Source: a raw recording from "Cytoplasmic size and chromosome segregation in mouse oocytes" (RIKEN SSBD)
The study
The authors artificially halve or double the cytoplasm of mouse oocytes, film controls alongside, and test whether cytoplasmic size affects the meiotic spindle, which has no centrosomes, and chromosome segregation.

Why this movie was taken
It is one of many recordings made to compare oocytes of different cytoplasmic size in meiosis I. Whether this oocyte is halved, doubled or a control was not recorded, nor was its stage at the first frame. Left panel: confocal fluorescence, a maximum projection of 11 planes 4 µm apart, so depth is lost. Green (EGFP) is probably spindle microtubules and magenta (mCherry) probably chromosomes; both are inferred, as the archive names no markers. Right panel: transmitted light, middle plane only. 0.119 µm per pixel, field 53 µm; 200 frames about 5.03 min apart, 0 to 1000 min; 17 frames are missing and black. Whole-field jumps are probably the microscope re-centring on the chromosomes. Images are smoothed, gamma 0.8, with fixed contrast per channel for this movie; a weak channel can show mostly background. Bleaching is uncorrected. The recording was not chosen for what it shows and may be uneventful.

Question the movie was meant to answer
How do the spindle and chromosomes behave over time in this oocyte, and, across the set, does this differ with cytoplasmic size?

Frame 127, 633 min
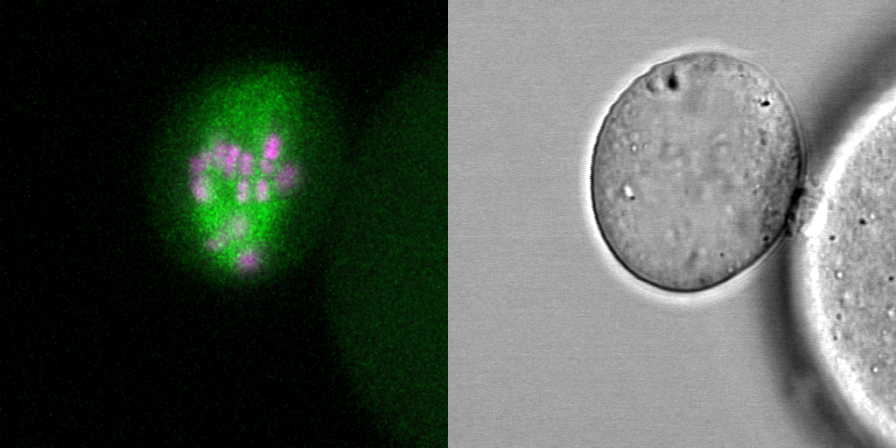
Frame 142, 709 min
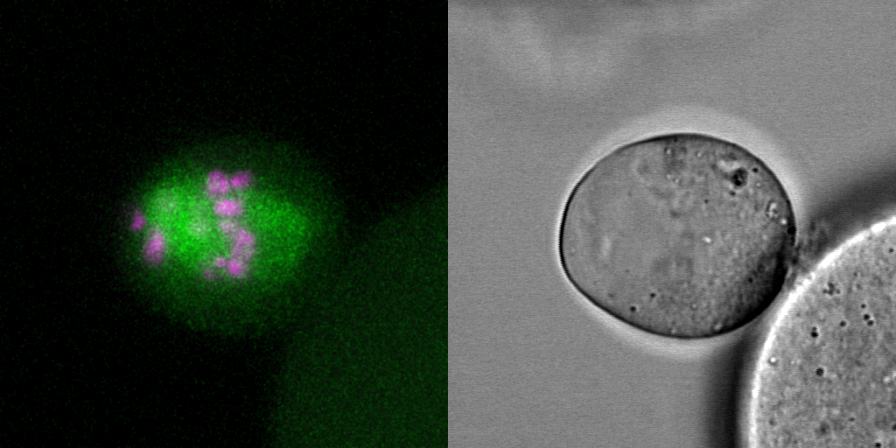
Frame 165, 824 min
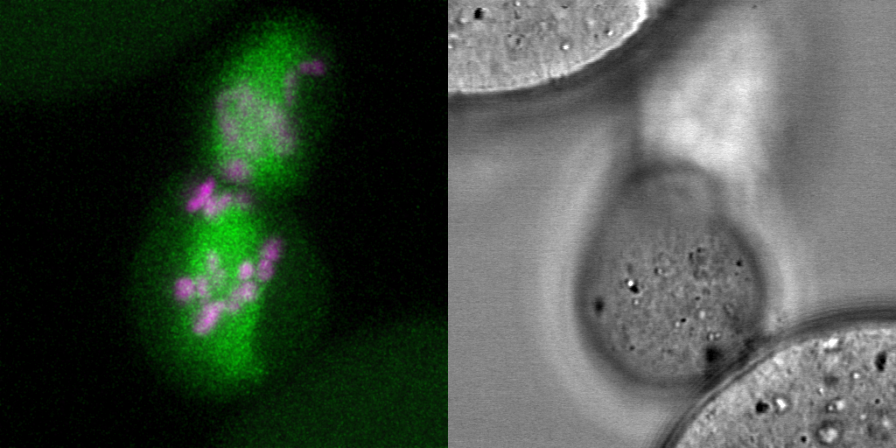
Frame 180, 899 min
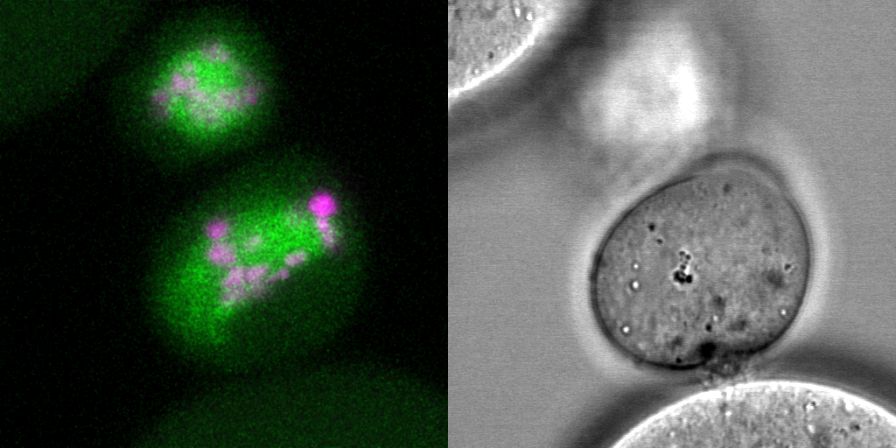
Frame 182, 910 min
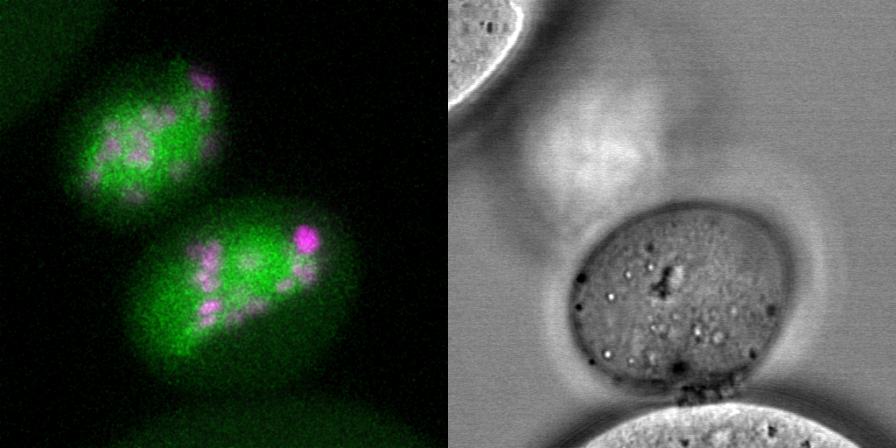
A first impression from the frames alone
The polar body spindle is about as long as the pre-anaphase oocyte spindle despite a far smaller cytoplasm. Seen: the polar body spindle reaches about 25 µm in a cell about 25 by 28 µm, nearly pole to cortex. The oocyte's meiosis I spindle measured about 23-25 µm at 342-377 min (up to 35 µm earlier) in a cell about 60 µm across. Those diameters imply roughly a tenfold or greater volume difference. Width differs more (about 12 versus 17 µm). Inference: length may scale weakly with cytoplasm while width or microtubule mass falls, or the cortex may set the length. This bears directly on the study's size question with an internal comparison. Caveats: the stages differ (meiosis I versus II-like), chromatin content differs, and tilt may shorten the oocyte spindle.

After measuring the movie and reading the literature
One polar body spindle nearly matches oocyte's length
In one mouse egg the polar body, with about a thirteenth of the egg's volume, built a division spindle almost as long as the egg's own had been, but only one of five polar bodies measured did so against its own egg and three had clearly shorter spindles, so no general rule about cell size follows.

The decisive measurements, 3D spindle size in polar bodies and their own meiosis II oocytes, cannot be made from these projections, and the one true sibling pair measured goes against equality.

After the first division the polar body of this oocyte re-forms a spindle and keeps it for hours. The first reader saw that it is about as long as the oocyte's meiosis I spindle. In the pixels it is 20.1 µm long (54 frames, maximum 22.7) and 9.9 µm wide. The oocyte spindle was 21.5 x 15.2 µm just before anaphase, but 26.6 x 14.7 µm about two hours earlier and 32-34 µm at its peak. So the length ratio is 0.93, 0.76 or about 0.6, depending on the reference. The cells differ about 13-fold in volume (calculated).

The near-match is not general. Of five polar body spindles in three movies, only this one comes near its own oocyte's meiosis I spindle. The neighbour's in the same movie is 10-15.5 µm, a shrivelled one in L24 is 11-12 µm, and that in L44 is 11-14 µm against its oocyte's 18-21.6. The fifth, in L24, is 16.1 µm. The L44 polar body is also smaller (20-21 µm) and was failing, so length scaling among small cells is not excluded. L15 makes no polar body.

The idea that width falls with cytoplasm fails a fairer comparison. In L24 a polar body and a meiosis II oocyte lie in the same frames, again about 13-fold apart in volume. Their spindles are 16.7 x 9.3 and 15.7 x 8.8 µm when mostly side-on, with a ratio of 1.05-1.06 at four thresholds. This is one pair, and the polar body is probably the neighbour's. Oocytes themselves go from 12-13 µm wide in meiosis I to 8-9 in meiosis II. The narrowing thus accompanies stage and chromosome content; which of these causes it is untested.

Projection could create part of the match by foreshortening the oocyte spindle. Chromosome spread along its axis did not grow as it shortened, which argues against tilt as the whole cause. The polar body spindles tilt too, and the short ones may be partly end-on or out of focus.

The nearest opened paper, PMC4728387, already argues that volume does not set mouse meiotic spindle size; PMC8774166 reviews an upper limit in large cells. What is left is a handful of polar body spindle lengths with mixed results. The source's full text could not be read. It is a small new case of a known kind.

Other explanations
1. Length does scale with cell volume in small cells: the two larger measured PBs (about 25-27 µm) have 16-20 µm spindles and the 20-21 µm PB (L44) has 11-14. Not excluded, about 30%; confounded because the L44 PB was failing; the other two short-spindled PBs were not sized.
2. Choice of reference: MI was already short. Partly true: ratio 0.76 against frames 45-59. Tilt as a contributor about 30%; disfavoured as the whole cause by chromosome spread and by L15, which holds 20-23 µm with an edge-on plate.
3. The cortex sets length. For: main PB poles lie near the cortex and one bulges. Against: the L24 spindle (16-17 µm) does not span its PB of about 25.6 µm. About 15%, main movie only.
4. The main PB spindle is abnormal or stretched: chromosomes sit at one pole and one half is dimmer. About 35% as a contributor.
5. The PB inherits concentrated midzone material. The midzone enters the PB; effect untested, about 15%.
6. Threshold artefact: unlikely for main (20, 40, 50%) and L24 (30-60%); it does matter in L44, where a fading spindle gives 13-21 µm at 30%.
These are not mutually exclusive.

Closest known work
PMC4728387 (opened), nearest: mouse/pig germinal vesicle exchange; concludes ooplasmic components, not volume, set meiotic spindle size; mouse MI 36.2 and MII 30.5 µm, fixed. Same: size not explained by volume, MII shorter than MI. Differs: between species, no PB measurement in the passages read. Left as new: live lengths of PB spindles, in five cells with inconsistent results.
PMC8774166 (opened): review; spindle size has an upper limit in large embryos and scales in smaller cells. Same principle, and it allows scaling among PBs. Differs: mitotic embryo spindles.
PMC7341875 (opened): mouse MI spindle 33.6 µm in controls, longer without wider after Nampt loss. No PB spindle in the passages read.
PMC12800424 (opened): DNA-to-cytoplasm ratio and spindle defects in mouse embryos. No PB spindle length in the passages read.
PMC12457643 (opened): EGFP-Map4 and H2B-mCherry in a related paper; fits the inferred markers.
PMC6680117 (not opened, abstract): live MII chromosomes.

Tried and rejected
Multi-Otsu segmentation switched background classes between frames; replaced by a local-ring background. Main PB after frame 187 rejected (dim half lost). Green-channel ellipse for main PB width rejected because it tracks the spindle halo. L15 cell size rejected: depends on threshold (about 48-71 µm). L24 before frame 164 not paired: MII spindle end-on. The first L24 comparison (hand-picked frames, 17.0 against 16.2) is replaced by all usable frames, which show the PB spindle slightly longer; the frames are repeats of one pair, so no statistical test is claimed. L24 frames 164-185 still include tilted MII views. The L24 PB was followed through field jumps and is probably the neighbour's. Neighbour PB in main: edge of focus, irregular outlines. Integrated microtubule mass not compared: maximum projection does not preserve it. Ten literature searches used; none found a measured PB spindle length.

